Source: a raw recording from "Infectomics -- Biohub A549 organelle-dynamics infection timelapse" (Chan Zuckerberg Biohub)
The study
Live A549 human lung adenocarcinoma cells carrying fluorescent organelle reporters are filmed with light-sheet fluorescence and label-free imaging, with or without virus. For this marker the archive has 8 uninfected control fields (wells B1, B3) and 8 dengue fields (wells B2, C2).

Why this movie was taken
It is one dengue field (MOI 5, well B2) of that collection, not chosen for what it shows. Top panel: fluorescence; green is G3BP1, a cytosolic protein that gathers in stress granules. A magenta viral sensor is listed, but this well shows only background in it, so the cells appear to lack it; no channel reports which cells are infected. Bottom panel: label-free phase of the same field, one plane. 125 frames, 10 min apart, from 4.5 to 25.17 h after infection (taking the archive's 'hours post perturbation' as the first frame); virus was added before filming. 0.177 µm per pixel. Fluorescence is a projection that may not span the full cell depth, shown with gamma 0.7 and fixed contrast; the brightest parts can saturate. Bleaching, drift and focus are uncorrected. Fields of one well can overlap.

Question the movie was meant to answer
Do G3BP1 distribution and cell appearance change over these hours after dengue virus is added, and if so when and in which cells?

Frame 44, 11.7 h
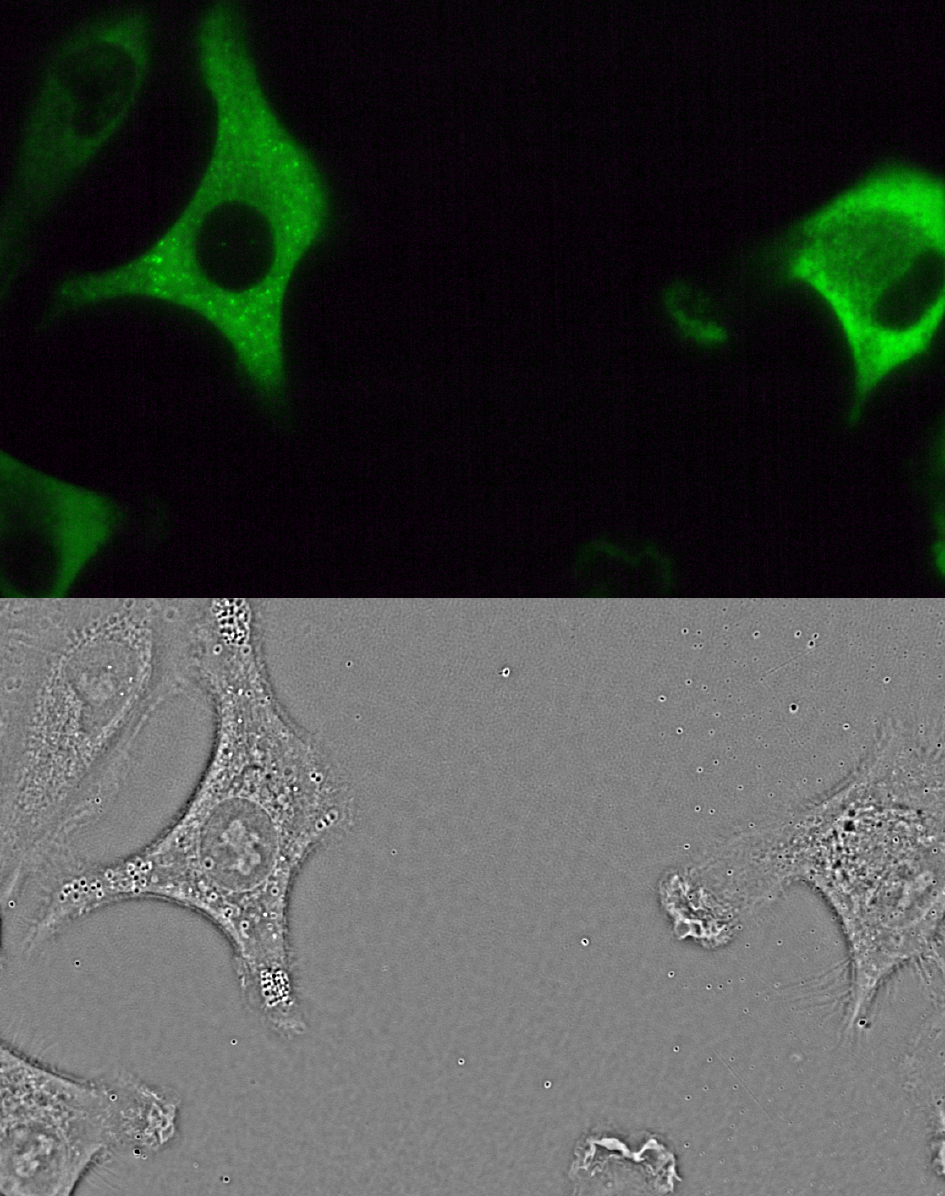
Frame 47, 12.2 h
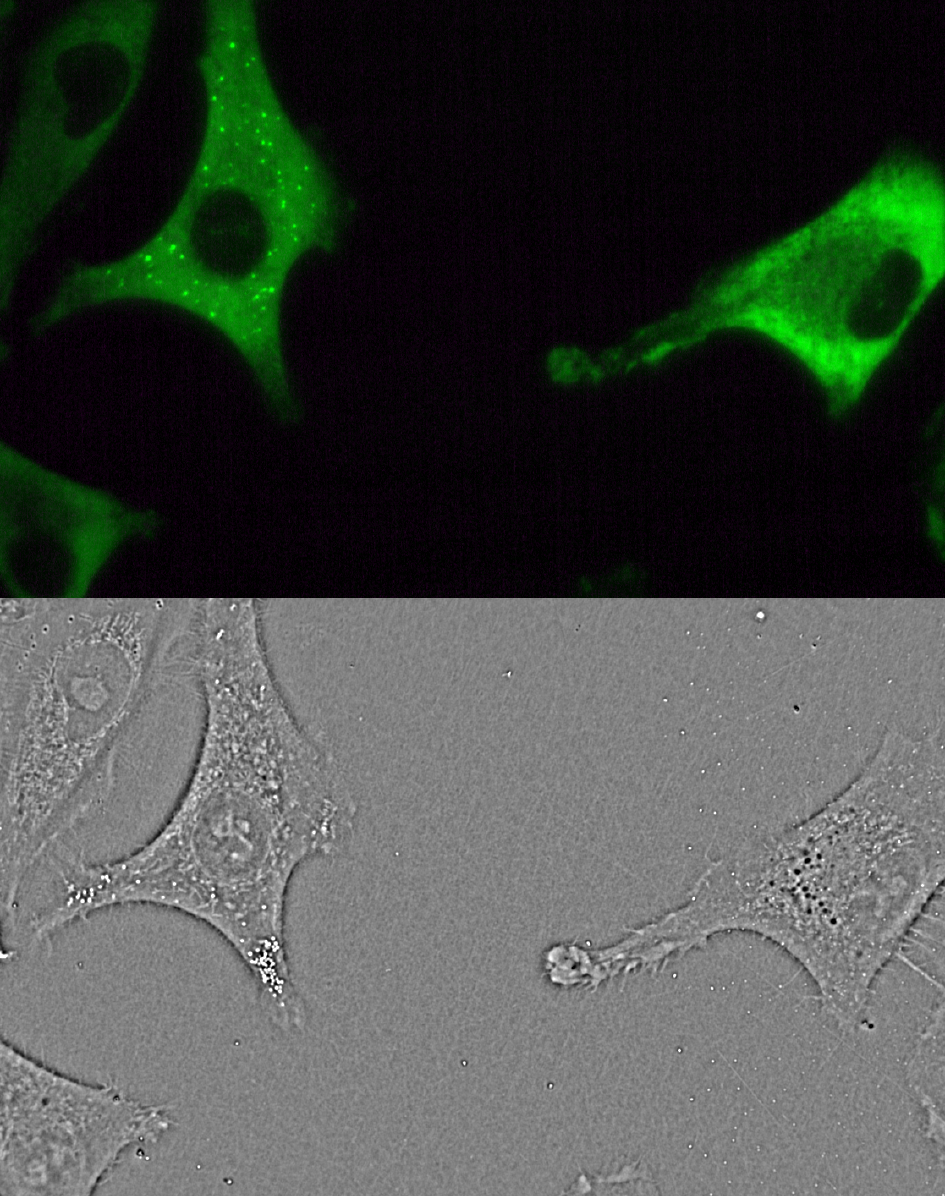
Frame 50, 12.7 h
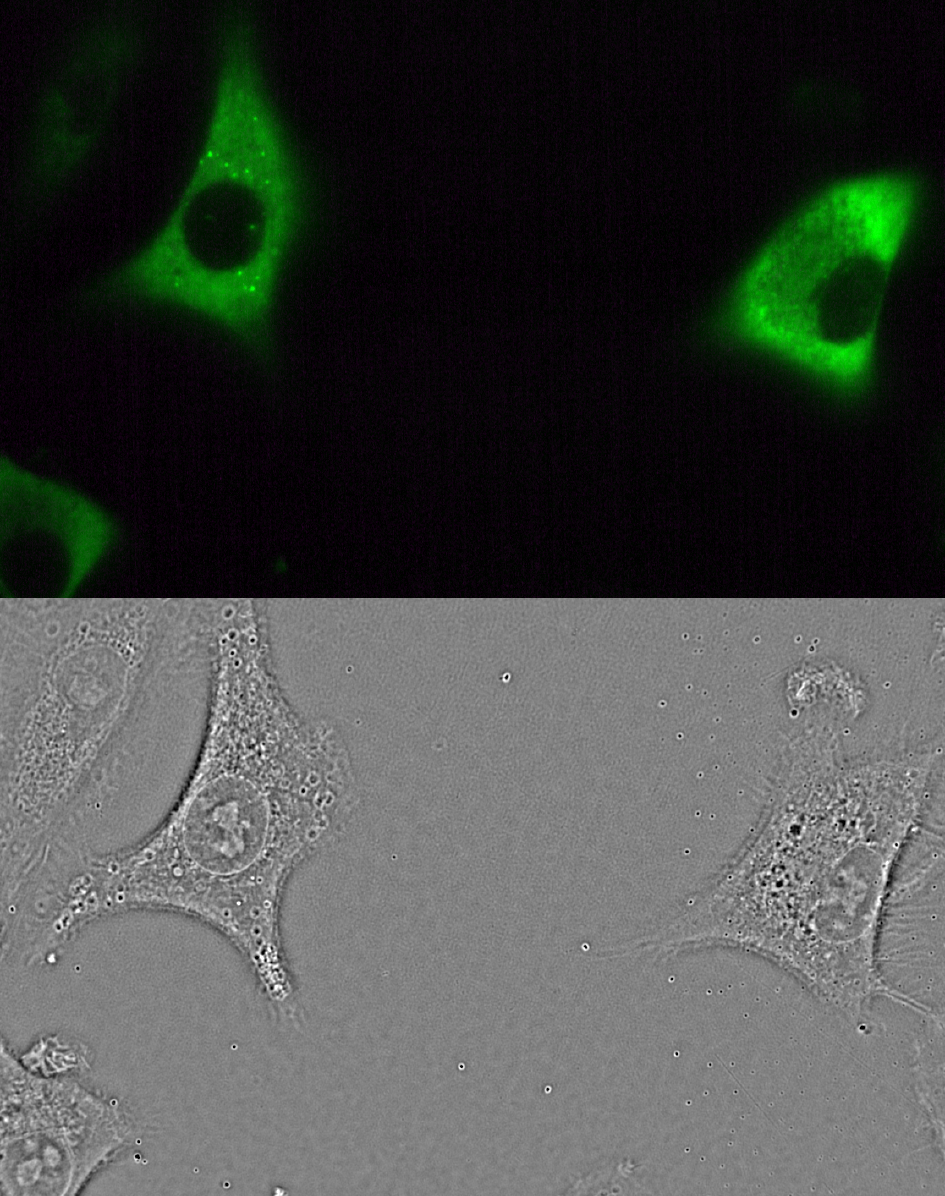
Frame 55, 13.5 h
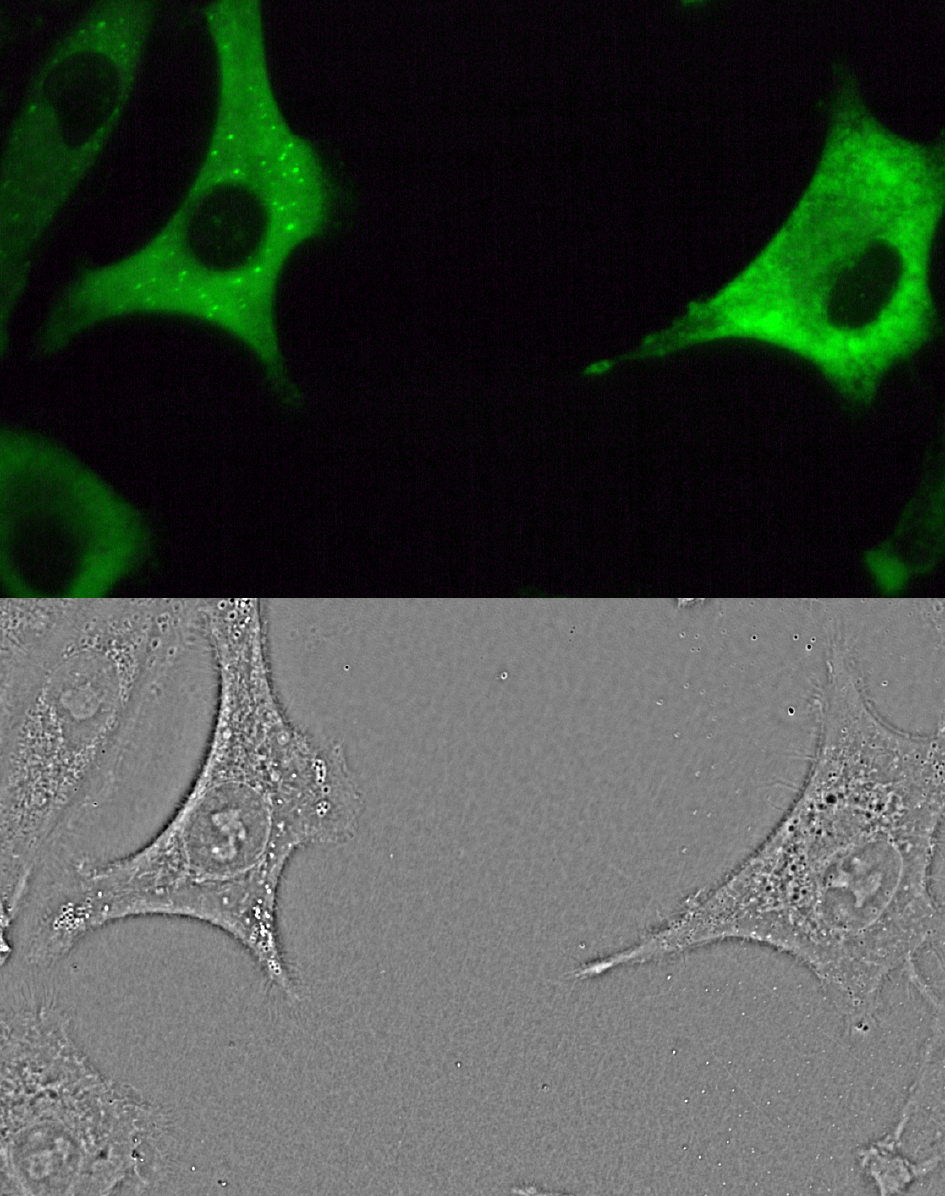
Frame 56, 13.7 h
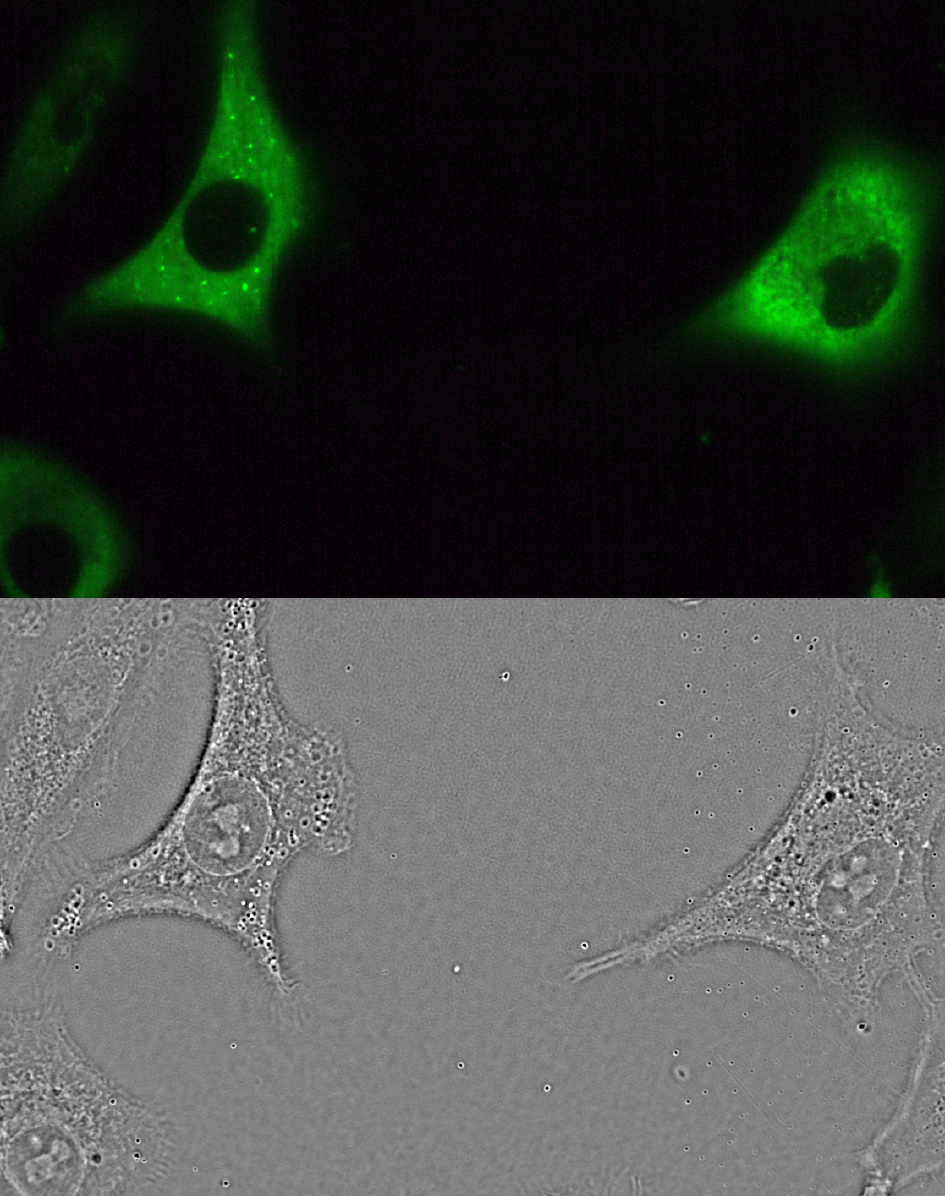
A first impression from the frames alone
Neighbouring cells show opposite dynamics: one locked granule state, others on-off. Seen: the central cell keeps bright foci from 11.7 h to the end. The upper-left neighbour forms them by about 13 h, is clear by 14.5 h and re-forms them at about 17.8-18.0 h. The far-side cell also loses and regains them. Central-cell foci remain visible in the same frames in which others are clear, so a field-wide focus shift is a weak explanation. Inference: cells may differ in the balance between eIF2alpha kinase and phosphatase activity, in viral RNA load, or in whether they are infected at all. The locked cell stays spread for 13.5 h without visible death.

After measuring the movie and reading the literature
Dots persist in one cell, cycle in two
In one dengue-treated field, one of three followed cells kept bright G3BP1 dots for about 13.5 hours while the other two formed dots, lost them and formed them again; what causes the difference was not tested.

G3BP1 is spread through the cytoplasm until translation arrest or RNA sensing makes it condense. What drives condensation here is untested: there is no infection reporter in this well and no readout of eIF2alpha phosphorylation, PKR, GADD34 or viral RNA.

What is seen is a count of three. One of three followed cells, the central one, goes from about one focus to 20-30 near 11.5-12 h and stays there to 25.2 h. Two of three go on, off and on. The right cell has about 33 foci near 20 h, about one by 22.2 h, and foci again from about 24.2 h. The upper-left cell has foci at 12.8-14.2 h, is clear at 14.5 h, and has them again from 17.8 h.

Could projection or focus produce this? Not readily. The right cell's edge sharpness is steady; the upper-left cell is clear in sharp frames and dotted in blurrier ones before. But the upper-left sharpness does fall later in its off period, its foci are few, one index spike there is unexplained, and the projection may miss depth, so the right cell is the stronger case. Deconvolved stacks would settle it.

Repetition is limited. Foci appear in all three other dengue movies opened, but a full cycle was seen in one cell of one of them, in the same well. In well C2 a cell with a transient episode lies beside a sustained one, and it shrank afterwards, so clearance need not be recovery. Two control fields, both from one well, showed no such episode in sampled frames and no comparable rise in focus density. Handling stress is not excluded, because there was no mock inoculum.

The reader's contrast is confirmed; its explanation cannot be judged. 'Locked' and 'cycling' are not shown to be cell types: the upper-left cell's second episode may last up to 7 h after a first of 1.5 h, though a dip around 20-21 h makes even this uncertain. Small round foci in A549 could also be RNase L-dependent bodies, which do not need PKR or eIF2alpha phosphorylation.

The nearest paper opened, Roth 2017, cites 'few sporadically oscillating SGs' in dengue-infected Huh7 cells and finds none itself; its 2012 source could not be opened. What remains new is modest: the same kind of behaviour in A549, with sustained and cycling cells in one field. The next test is per-cell tracking in all 16 fields, then PKR-, GADD34- and RNase L-null cells with end-point staining.

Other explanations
1. Focus or projection depth, as whole explanation about 5%. For: upper-left sharpness drops while off, and the projection may not span the cell. Against: sharp frames 61-62 are clear, blurrier frames 51-57 show foci, the right cell's sharpness is flat, and central foci persist.
2. RNase L-dependent bodies rather than canonical stress granules, about 25% (overlaps the main explanation). For: small round G3BP1 foci in A549. Undecided: no marker; identity was not tested.
3. Handling, light or reporter stress, about 10%. Against: no matching rise in two control fields. Weakness: one control well, and no mock inoculum. A shared pulse alone does not explain the different timing, but different sensitivities of cells to it could.
4. Cell decline or death, about 10% for single cells. For: the C2 cell that cleared later shrank; the right cell becomes vacuolated. Against: neither main-field cycling cell visibly died or divided.
5. Different infection load or start time: cannot be separated.

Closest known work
Nearest opened: PMC5225315 (Roth 2017, keyword passages). It states that earlier work (Ruggieri 2012) found dengue-infected Huh7 cells 'induced few sporadically oscillating SGs', and itself found none detectable in dengue-infected Huh7. Same: dengue and oscillation. Left here: A549 cells, and one sustained cell beside two on-off-on cells; that is a modest extension.
PMC3873964 (Ruggieri 2012): tried, not in the open collection. It is the direct precedent and may already show mixed dynamics.
PMC7008361 (Burke 2020, passages): RNase L-dependent G3BP1 bodies in A549 after poly(I:C); mentions the GADD34 periodic-reinitiation model. No dengue passage was returned by the keyword search.
PMC13497286 (2026, passages): G3BP1 imaged every 10 min with MHV and SFV, mean counts per cell, not individual cycling.
PMC6613768 (Zika) and PMC8857493 (JEV and flaviviruses): abstracts only, granule suppression or disassembly.

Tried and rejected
Two low-threshold detectors counted texture, nuclear dots and edges; a check also gave the upper-left cell high counts before any foci were visible. They disagree with the image reading for that cell and were replaced by the masked measure.
Whole-field density has a texture background: controls (26-51) start above some virus fields (10-24), so only trends are used.
One control cell (B_1_001001, frames 115-125) has bright puncta on its ragged edge; I read these as membrane protrusions, by eye only.
Folder other4 was measured but its identity was not confirmed, so it is not counted among the movies opened; it too rose (10 to about 95).
Searches did not return the stochastic-switch or HCV-oscillation papers. Not done: per-cell tracking in the other movies, field-overlap test, deconvolved stacks, the remaining fields.
Correction to my first version: the statement that foci form 'commonly' is withdrawn, as no denominator was counted.

